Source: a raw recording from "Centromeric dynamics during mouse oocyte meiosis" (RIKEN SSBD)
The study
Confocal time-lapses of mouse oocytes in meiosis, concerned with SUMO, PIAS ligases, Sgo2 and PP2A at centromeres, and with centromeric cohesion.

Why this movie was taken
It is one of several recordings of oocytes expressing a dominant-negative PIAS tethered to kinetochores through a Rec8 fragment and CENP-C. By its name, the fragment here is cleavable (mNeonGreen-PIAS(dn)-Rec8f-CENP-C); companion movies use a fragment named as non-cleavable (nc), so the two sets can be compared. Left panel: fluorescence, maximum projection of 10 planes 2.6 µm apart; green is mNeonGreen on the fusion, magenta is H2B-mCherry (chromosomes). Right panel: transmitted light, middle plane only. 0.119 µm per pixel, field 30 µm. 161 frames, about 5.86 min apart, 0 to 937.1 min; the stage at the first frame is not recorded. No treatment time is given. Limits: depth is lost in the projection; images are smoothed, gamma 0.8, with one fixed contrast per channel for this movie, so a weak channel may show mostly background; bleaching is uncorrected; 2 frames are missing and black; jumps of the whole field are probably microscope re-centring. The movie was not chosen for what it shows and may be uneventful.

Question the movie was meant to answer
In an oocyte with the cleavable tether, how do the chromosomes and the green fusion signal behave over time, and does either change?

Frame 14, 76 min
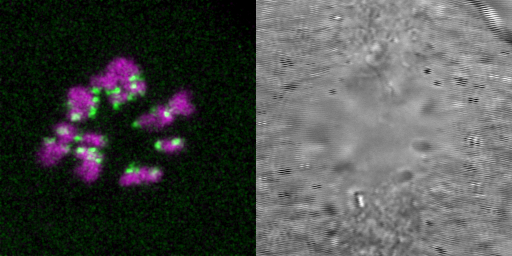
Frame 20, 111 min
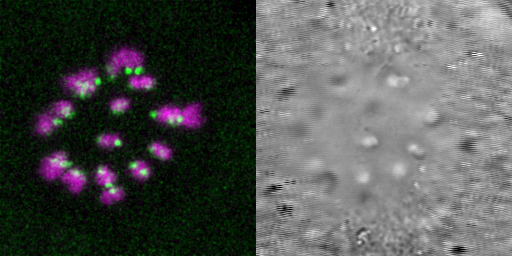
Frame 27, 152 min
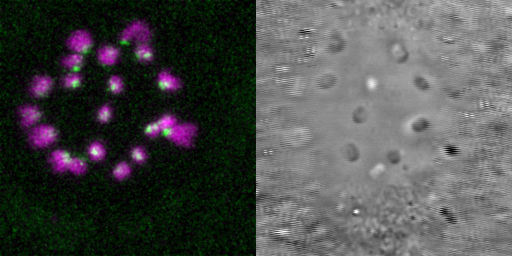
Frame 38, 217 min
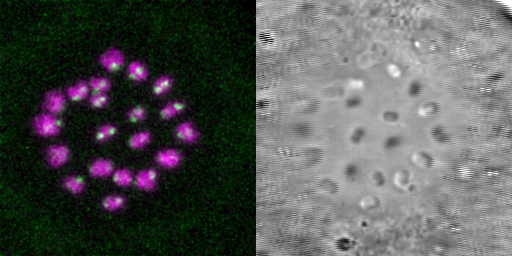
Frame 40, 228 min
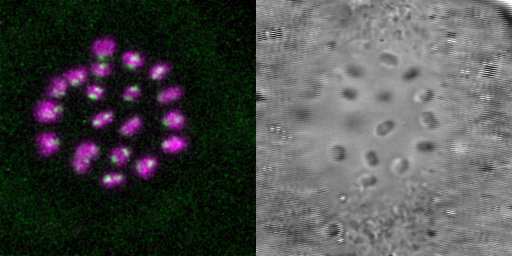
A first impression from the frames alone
Centromeres slowly lose the PIAS fusion while homologues are still joined. Seen: mNeonGreen foci are strongest on bivalents at about 50-120 min. Their contrast then falls gradually to less than half by 416 min, with every bivalent still intact. H2B-mCherry on the same chromosomes does not fade in parallel. Established: separase should act at anaphase onset, so this decline comes too early for normal cleavage of the Rec8 link. The notes say non-cleavable companions also fade before anaphase. Inference: CENP-C binding sites turn over, endogenous CENP-C competes, or mNeonGreen bleaches. If the protein really leaves, the local PIAS block would be strongest in early prometaphase and weaker when cohesion is tested at anaphase, which matters for interpreting the whole tether comparison.

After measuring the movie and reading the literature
Centromere label fades before the first division
In six of six filmed mouse eggs carrying an artificial green protein tethered to centromeres, the green spots appear when the nucleus opens and fade to about a half to a quarter before chromosomes separate, whether or not the tether can be cut; how much is dye bleaching and how much is protein leaving was not decided.

What cannot be decided comes first: the tests separating bleaching from protein loss (changed frame rate, FRAP, a stable green centromere marker, raw stacks) could not be run. The fade is seen; its cause is untested.

In six of six oocytes, three with the cleavable and three with the non-cleavable link, the fusion first appears on chromosomes when the nucleus opens, then the centromere foci dim before anaphase or in late meiosis I. In the main movie the 30 brightest foci fall from 11.3 to 5.2 by frames 66-72, with bivalents intact and H2B-mCherry not fading. End ratios are 0.32-0.53, or 0.26-0.47 after subtracting a matched noise floor. Early foci saturate the display, so the true fall is larger. Premature separase cleavage is not needed, since three of three non-cleavable movies fade too.

Could the projection make it? Depth is lost and planes are 2.6 µm apart, so single values are uncertain; but the fade is smooth in six movies with different spindle orientations, and red does not fade with it in the main movie.

Diffuse green on the chromosome arms, also loaded at this time, fades with half-times of 34-55 min in six of six movies, against 216-326 min for the foci. Shared bleaching cannot explain the faster rate unless foci were gaining protein, so most arm-bound fusion probably leaves or moves. This was not in the first reader's account.

In L45, the one movie with no separation in the late frames viewed, the foci level off well above noise while scanning continues. So protein is replaced, or real loss had ended. This is one movie; its spindle turned side-on near the start of the plateau, and after anaphase two non-cleavable movies sit near the noise floor.

I favour bleaching of a slowly exchanging CENP-C pool with partial refilling (about 55%) over real net loss (about 30%). Two results lean against bleaching alone: unscanned chromosomes in L55 returned with 54, where 85 was expected, and those in mut L20 returned with few spots. Both are confounded. DT40-like exchange would also refill the foci between frames.

The nearest paper opened, PMC8942963, reports slow mitotic CENP-C turnover and M-phase-only localisation of a CENP-C fragment. New here is the hours-long fade and the transient arm coat of this fusion in mouse oocytes. The source paper was not available. Practical caution: a cleavage readout needs the anaphase drop against the non-cleavable form, not the slow fade.

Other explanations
1. Real net loss of fusion at centromeres (unloading, weaker binding, competition by endogenous CENP-C), about 30%. For: the L45 plateau; off-chromosome green does not fall; the arm pool fades faster than the spots under the same light in 6 of 6, so loss by a route other than bleaching occurs there. Against: arms need not behave like the CENP-C-anchored pool; spots could themselves be gaining protein; no direct evidence of loss at centromeres.
2. Depth, focus, projection or spot splitting as main cause, about 8%. For: maximum projection, planes 2.6 µm apart, turning spindles. Against: red does not fade in parallel in L55, fade is smooth in 6 of 6 despite different orientations.
3. Premature separase cleavage as main cause, about 3%. Against: 3 of 3 non-cleavable movies fade too (no formal test of equality with 3 against 3).
4. Contrast change, bleed-through or display artefact, about 2%. Against: one fixed contrast per movie; saturation hides the fall; green on red chromatin before NEBD is at floor.
Remaining 2%: unlisted.

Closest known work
Nearest: PMC8942963 (opened), FRAP in chicken DT40 cells: CENP-C slow in mitosis; a C-terminal CENP-C fragment localises to kinetochores only in mitosis. Same: CENP-C anchor, M-phase loading, slow turnover. Differs: mostly endogenous CENP-C, mitosis, minutes. Left as new: the hours-long fade and the transient arm coat of this artificial fusion in mouse oocytes.
PMC10721191 (opened in part): Drosophila oocytes, CENP-C exchanges in prophase when a replacement source exists. Differs: days of prophase, fly.
PMC13679647 (opened in part): mouse oocytes, CENP-A and CENP-C lower with age; acute CENP-A loss affects CENP-C. Differs: ageing and depletion, not hours of normal MI.
PMC10918099 (opened in part): mNeonGreen less photostable than EGFP; HeLa H2B.
PMC8013787 (opened in part): nothing on SUMO or PIAS in the passages returned.
PMC8629431 (abstract only): Rec8 cleavage in mouse oocytes.

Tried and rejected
Total green over chromosomes against a cytoplasmic ring: mixes arms with spots and fails where cytoplasm is brighter than the spindle (L45: 17 of 1559).
Arm signal against far background: failed in L45; replaced by local background with spots excluded.
Unscanned egg chromosomes in L55, mostly outside the field between about frames 74 and 112: half the pre-anaphase flux is about 85, on return 54; bleaching alone predicts about 85, continued loss about 40-45. This leans against bleaching alone, but sister foci separate in MII and fall below threshold, so inconclusive. The scanned polar-body set fell from 96 to 57 within frames 82-95, but it is cut off from the egg cytoplasm and its focus changes.
mut L20: chromosomes near the field edge from frame 104 had few spots on return; this also leans against bleaching alone, but identity and focus are uncertain.
Late plateau as a general rule: dropped; shown in MI in 1 movie only, and near floor in 2 movies after anaphase.
Exposure number against time: intervals too alike.

